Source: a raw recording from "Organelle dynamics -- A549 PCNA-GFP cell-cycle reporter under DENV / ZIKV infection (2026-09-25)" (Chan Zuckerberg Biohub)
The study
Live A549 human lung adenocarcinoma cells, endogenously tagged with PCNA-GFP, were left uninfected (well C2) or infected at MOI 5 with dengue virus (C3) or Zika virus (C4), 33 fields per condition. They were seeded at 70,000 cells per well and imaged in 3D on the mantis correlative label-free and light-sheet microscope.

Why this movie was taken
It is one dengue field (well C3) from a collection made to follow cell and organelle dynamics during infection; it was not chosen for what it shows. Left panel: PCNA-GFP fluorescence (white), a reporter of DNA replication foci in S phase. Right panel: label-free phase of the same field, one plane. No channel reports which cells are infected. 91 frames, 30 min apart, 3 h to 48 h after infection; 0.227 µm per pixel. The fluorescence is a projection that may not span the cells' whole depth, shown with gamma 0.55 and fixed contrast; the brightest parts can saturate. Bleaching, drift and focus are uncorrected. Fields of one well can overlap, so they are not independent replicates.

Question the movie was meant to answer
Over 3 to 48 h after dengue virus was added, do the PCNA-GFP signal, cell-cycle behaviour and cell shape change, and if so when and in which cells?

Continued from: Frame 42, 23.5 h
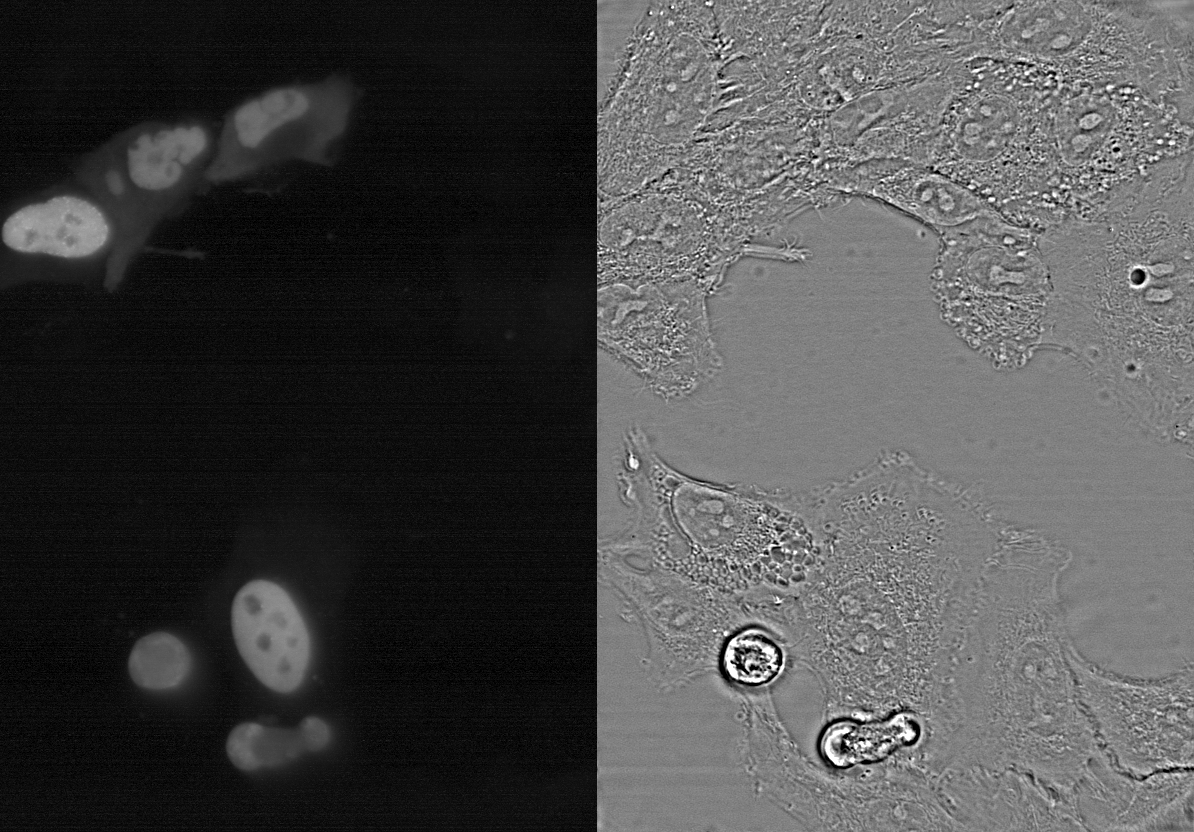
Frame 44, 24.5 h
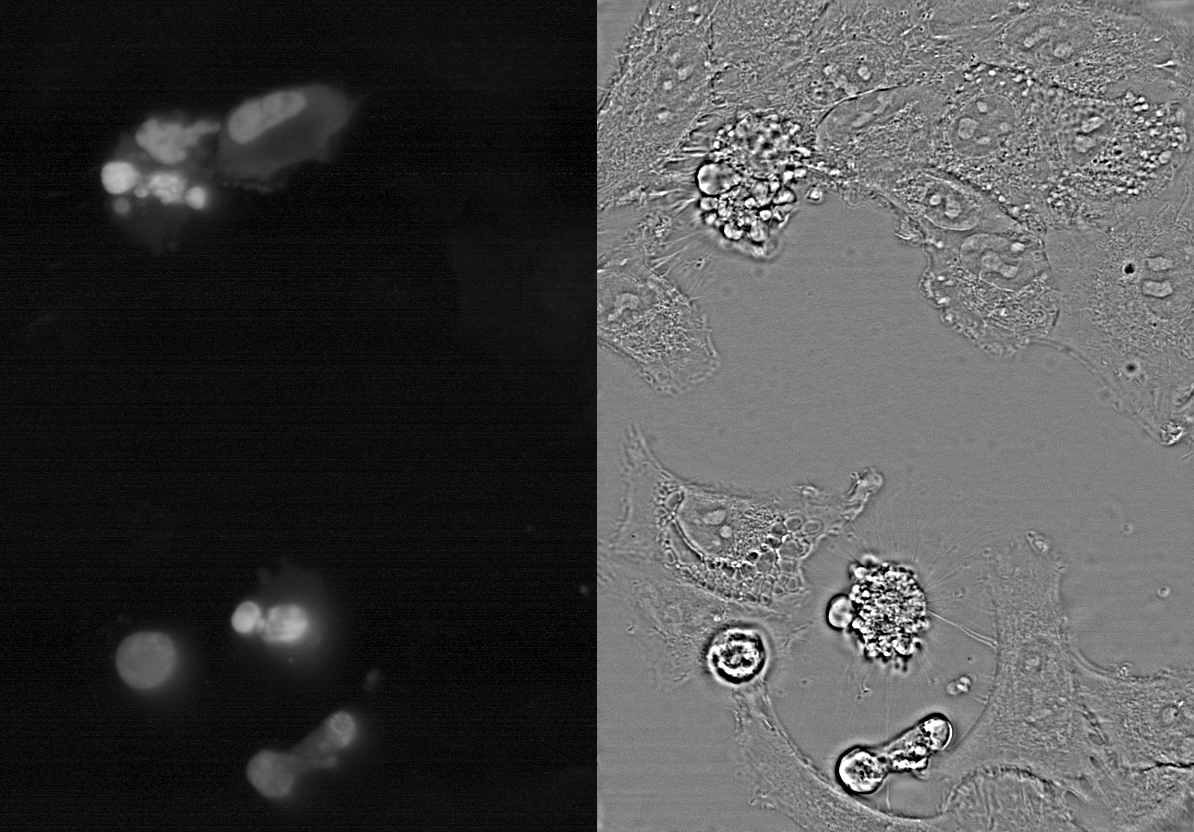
Both labelled cells that had not divided die within the same half hour. At 24 h, the lower one is already drawing in its edge and leaving retraction fibres; by 24.5 h it is a mass of blebs, its PCNA packed into a few bright bodies. The upper one still has small nuclear puncta at 24 h, then collapses the same way. Mitotic rounding would leave PCNA diffuse, so clumping with vigorous blebbing points to apoptosis. The lower cell's G2-like delay thus ended in death, whereas the upper one probably died with S phase unfinished, so death is not tied to one cycle stage. Light damage concentrated in PCNA-GFP-bright cells is a weak explanation on its own, because labelled cells in three uninfected fields imaged the same way stay healthy at this time; dengue is therefore more plausible, though nothing marks these cells as infected.

The daughter with the lobed nucleus overlaps the upper blebbing mass; its nucleus looks ragged, so it may be dying too. Its sister remains attached. The vacuolated cell survives, with larger, more widespread vesicles, and extends a protrusion beside the vacated substrate.

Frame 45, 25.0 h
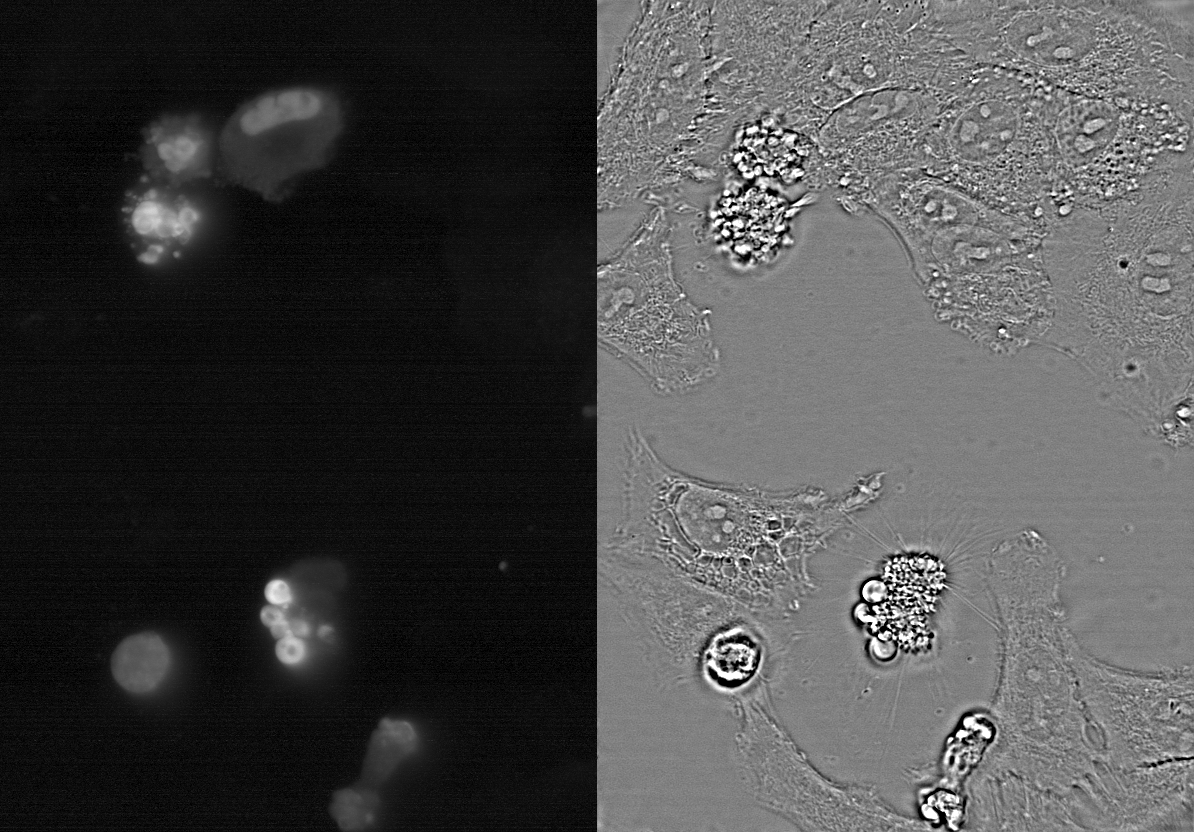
The daughter with the lobed nucleus is now clearly dying too: the single blebbing mass of 24.5 h resolves into two rounded, fragmenting cells. The daughter's remaining PCNA is a compact clump in the upper one, while the formerly undivided cell below it breaks its brighter PCNA into round bodies and small scattered fragments. Of the six labelled cells present after the divisions, five have now died or are dying. The last, her sister, stays spread with focus-free nuclear PCNA around its nucleoli and an indented nucleus, so it is not visibly replicating.

The lower dying cell now carries most of its PCNA in smooth spheres budding from one side, some with brighter rims, while its granular body is dim. Nuclear material is probably being packed into apoptotic bodies, as caspase-driven blebbing does in other cells. Retraction fibres still hold it to the substrate.

Nearly all barely labelled neighbours, including the vacuolated cell, remain spread. High PCNA-GFP level could still sensitise cells to infection or light, but uninfected labelled cells do not die in this way at this hour, so light on its own is unlikely.

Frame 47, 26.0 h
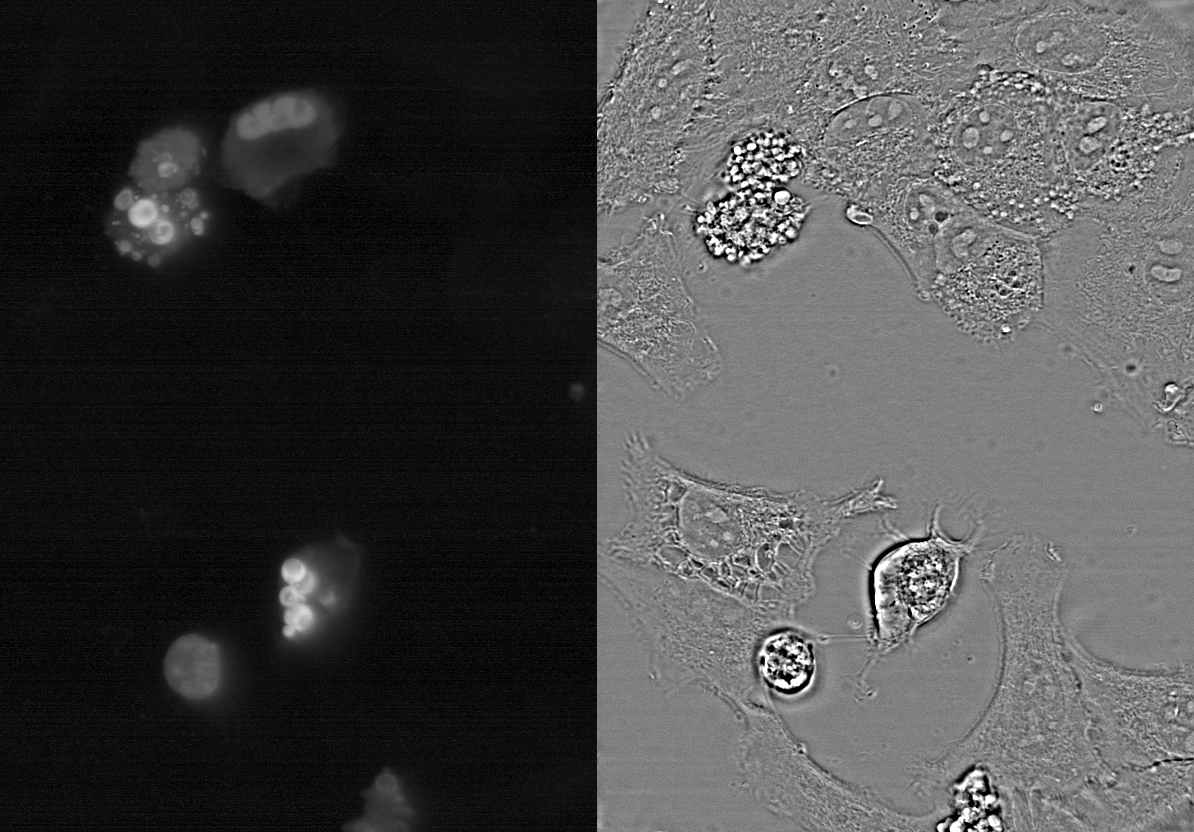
The lower dying cell has passed the violent stage of its death. Its many small blebs give way to a few large lobes by 25.5 h, then to a smooth outline around a granular core by 26 h, with most fine retraction fibres gone. Blebbing needs ATP and actomyosin, so this probably marks energy failure and swelling toward secondary necrosis. Its bright PCNA spheres persist, arguing against recovery and suggesting that much of the PCNA remains trapped in nuclear fragments or blebs.

The upper formerly undivided cell still blebs while its PCNA separates into distinct spheres of varied size. In the dying daughter beside it, the clump gives way to mostly diffuse PCNA with a small ring, probably because nuclear contents are leaking into the cell body. Her sister stays attached, with a lobed, focus-free nucleus.

The vacuolated cell survives. At the upper island's lower edge, one of the barely labelled daughters born at 18 h gathers a dense, coarsely granular, vesicle-rich body against her nucleus while the rest of her cytoplasm stays thin. This is a reorganised organelle mass, perhaps ER, rather than general shrinkage, so visible change is not confined to bright PCNA-GFP cells.

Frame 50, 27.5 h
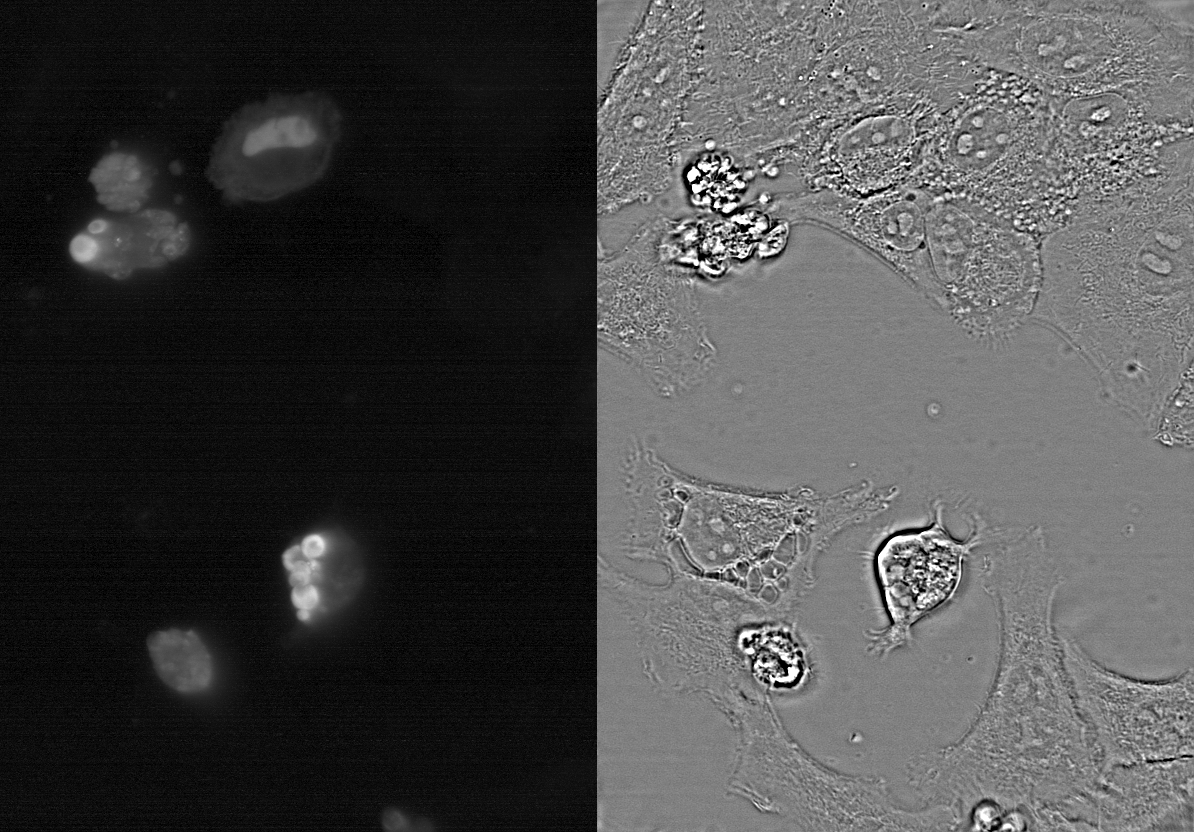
The upper formerly undivided cell breaks up further. By 26.5 h it sheds small PCNA-containing bodies toward the surviving daughter, and its spheres then give way to one dominant body, a smaller one and diffuse PCNA through the remnant. Apoptotic fragmentation probably continues while nuclear PCNA leaks or the fragments fuse or detach. The dying daughter beside it shrinks into a granular remnant with mostly diffuse PCNA. The lower dying cell keeps its bright spheres and some attachments, so its collapse has slowed.

The surviving labelled daughter stays attached without replication foci, but by 27.5 h her outline is more oval and her cytoplasm more granular around the nucleus. This may be early stress or simply a shape change.

The vacuolated cell's many vesicles become fewer and larger around its nucleus, probably by fusion and swelling; their origin remains unknown. In the cell at the upper island's lower edge the dark vesicles fade, but the granular body persists as a rounded mass that presses her nucleus to one side. Flaviviruses, including dengue, gather ER into perinuclear replication compartments (PMC10754076); that is one possible identity, unproven without an ER or viral marker.

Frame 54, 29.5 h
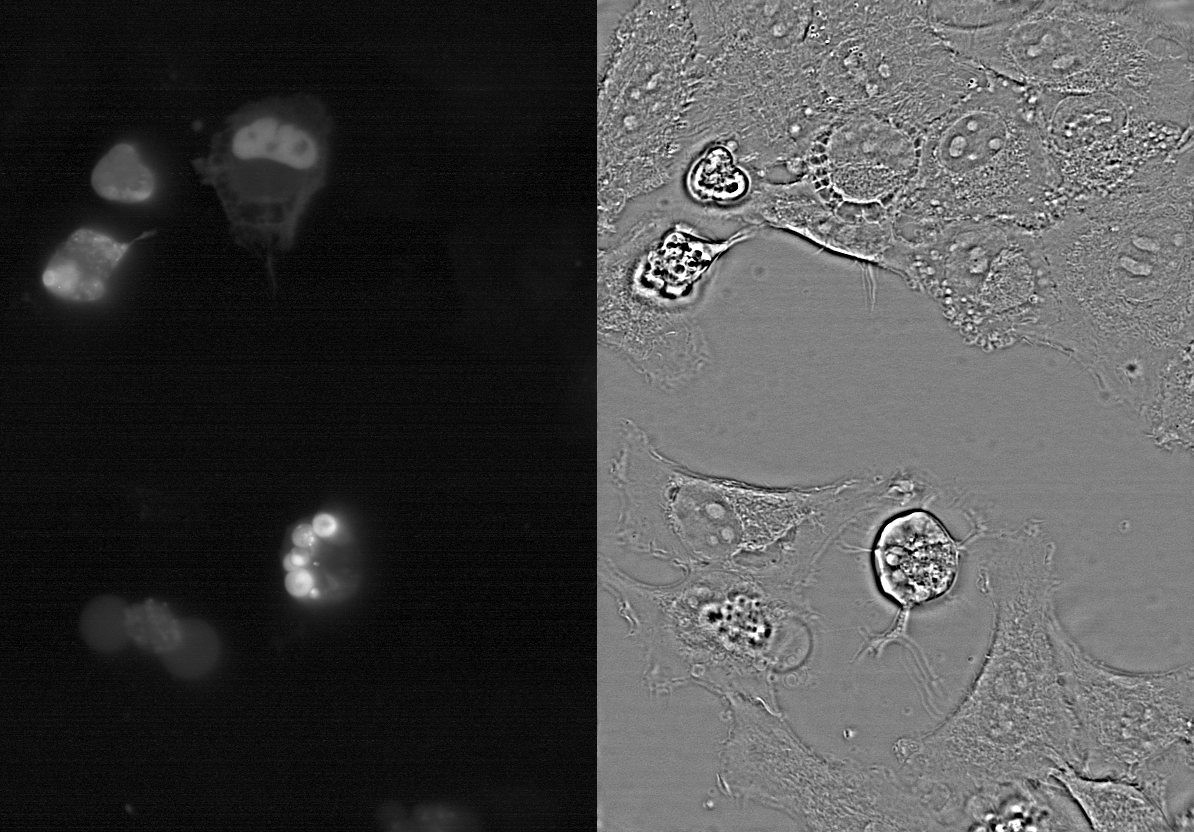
The surviving lower vacuolated cell largely clears its vesicles: they shrink between 28 and 28.5 h and are almost gone by 29.5 h, while it stays spread. Vacuolation was therefore reversible rather than an immediate step to death; membrane recycling or fusion with the cell surface could explain it.

Below it, one dead daughter goes from a compact body at 28 h to one with two large, smooth balloons by 28.5 h, filled with dim, even PCNA. This fits secondary necrosis: the membrane lifts off as water enters and soluble PCNA spreads into it. The two upper dying cells stop blebbing and their PCNA becomes mostly diffuse, while the lower one keeps its spheres.

The surviving labelled daughter re-extends toward the open substrate. Her focus-free nucleus is fuller but curves around a round, PCNA-poor area. In phase that area is finely granular and bounded by vesicles from 28 h, so it is an organelle mass, not an empty vacuole. A barely labelled neighbour below her has a similar mass indenting its nucleus. Dengue-remodelled ER fits, though crowded Golgi or endosomes are not excluded.

A right-edge cell rounds on fibres at 28 h and leaves cells with a fresh border by 28.5 to 29 h, so it probably divided.

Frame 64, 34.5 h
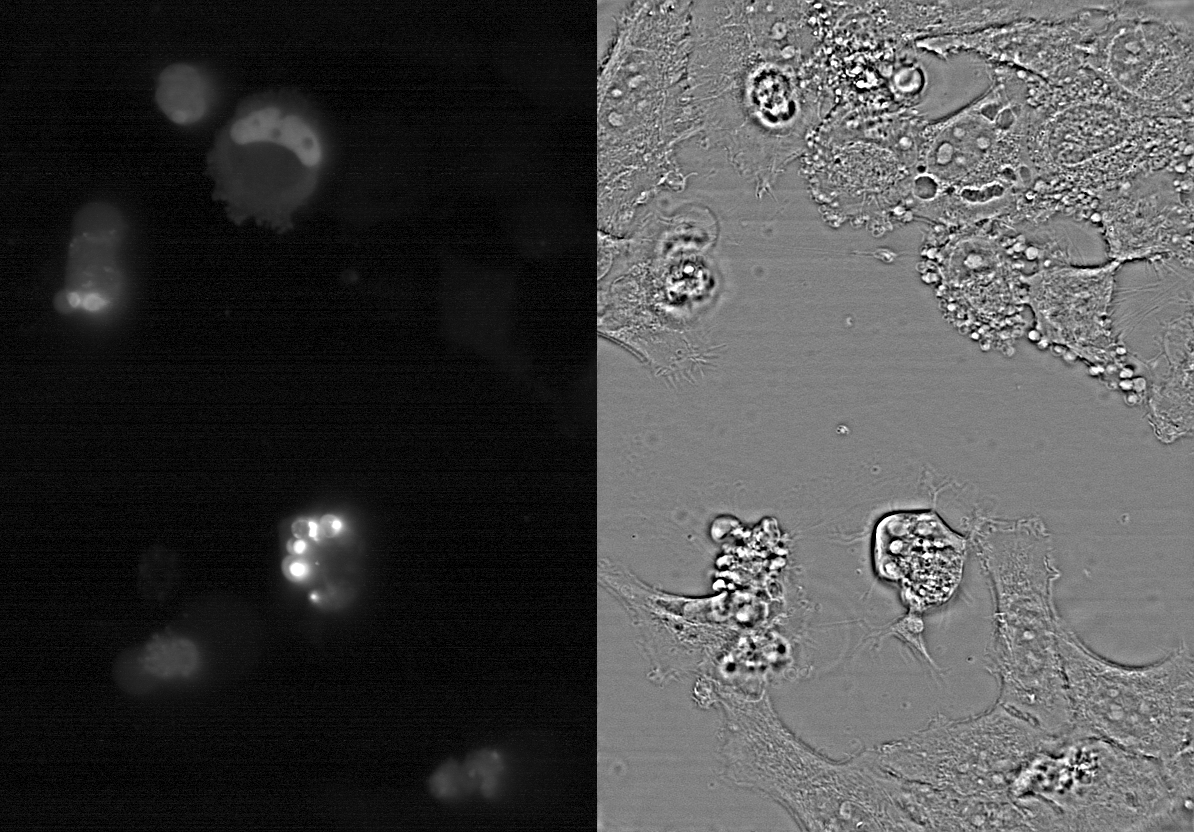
Death and stress now reach the barely labelled cells, weakening label-dependent light damage as the sole cause. A cell at the top of the upper island is a blebbing, granular remnant with a balloon by 31.5 h. The lower cell that had cleared its vesicles draws in at 34 h and collapses into blebs by 34.5 h, so its recovery was only temporary. An upper-island cell rings its nucleus with large vacuoles from 31 h, and a neighbour with a granular juxtanuclear mass fringes itself with round blebs by 33.5 h, both still attached. Spreading dengue damage is plausible, but unproven.

Cycling has not stopped. A lower cell rounds with a metaphase plate at 31 h and yields daughters by 31.5 h; an upper-right cell rounds at 33 h and divides by 33.5 h. A right-hand cell packed with vacuoles at 31.5 to 33 h clears them by 33.5 h, contracts on fibres with an apparent chromosome plate at 34 h and is cleaving by 34.5 h, so vacuolation does not commit a cell to death.

The surviving labelled daughter withdraws her protrusion; her crescent nucleus remains focus-free 19 h after division. Some uninfected daughters wait as long, so arrest need not be invoked. The upper formerly undivided cell balloons by 33 h, fitting secondary necrosis, while the earlier dead daughter's balloons dim, probably as PCNA leaks out.

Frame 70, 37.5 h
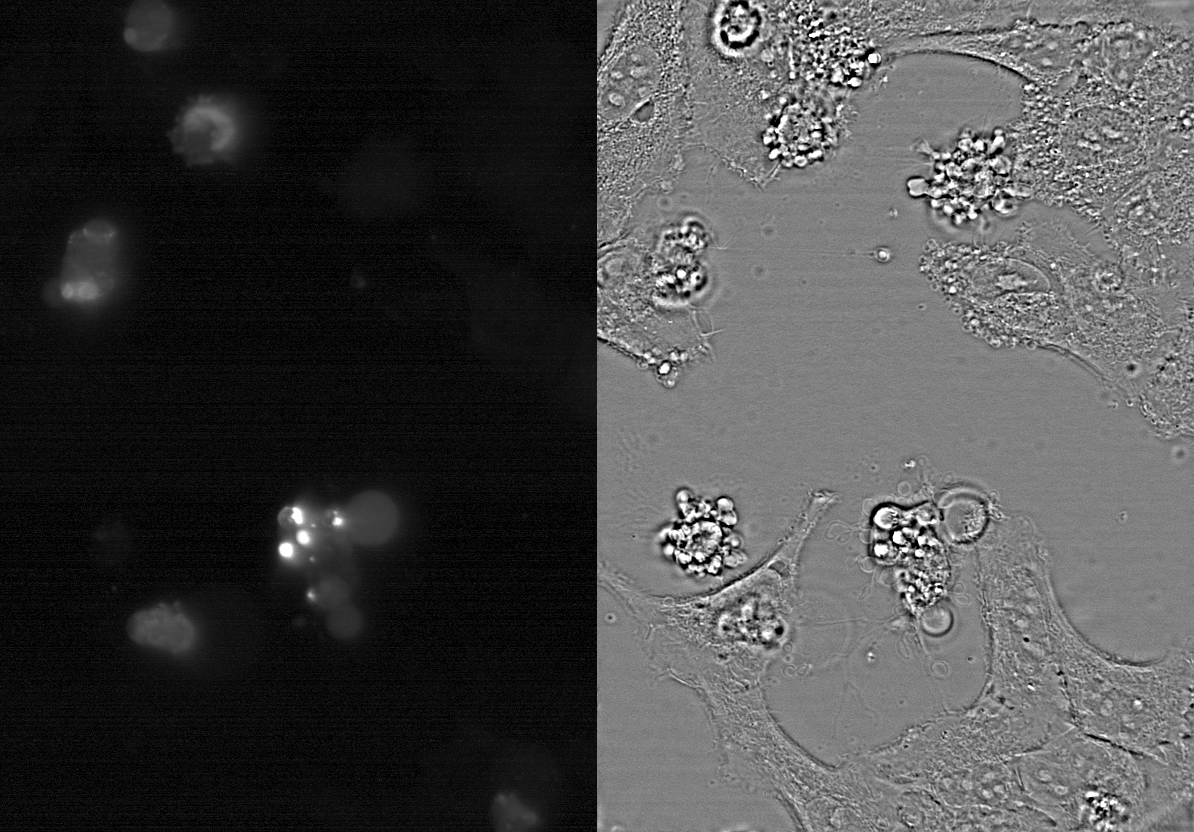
The last labelled survivor dies, so all six labelled cells present after the divisions have now died or are dying. Her crescent nucleus stays focus-free as she narrows from 36.5 h. Between 37 and 37.5 h she abruptly contracts into a blebbing ball holding a small, curved patch of PCNA. This is probably apoptosis, about 22 h after her division and without any visible S phase; a long G1 is enough to explain that, since uninfected daughters in this experiment can stay focus-free for more than 19 h.

A barely labelled upper-island cell takes a similar course: its large perinuclear vacuoles become indistinct by 36 h, then it blebs at 36.5 h and pulls free. As in the lower vacuolated cell, loss of vacuoles precedes collapse. The right-hand cell that divided after clearing its vacuoles instead leaves spread daughters, so the sequence is not obligatory. The bleb-fringed neighbour smooths its edge and stays spread, so that stress was not immediately lethal.

The lower dying labelled cell balloons by 37 h, dim PCNA filling the swellings, consistent with secondary necrosis 12.5 h after collapse. A lower neighbour extends a protrusion beside the dead cells. Dengue remains only one possible cause.

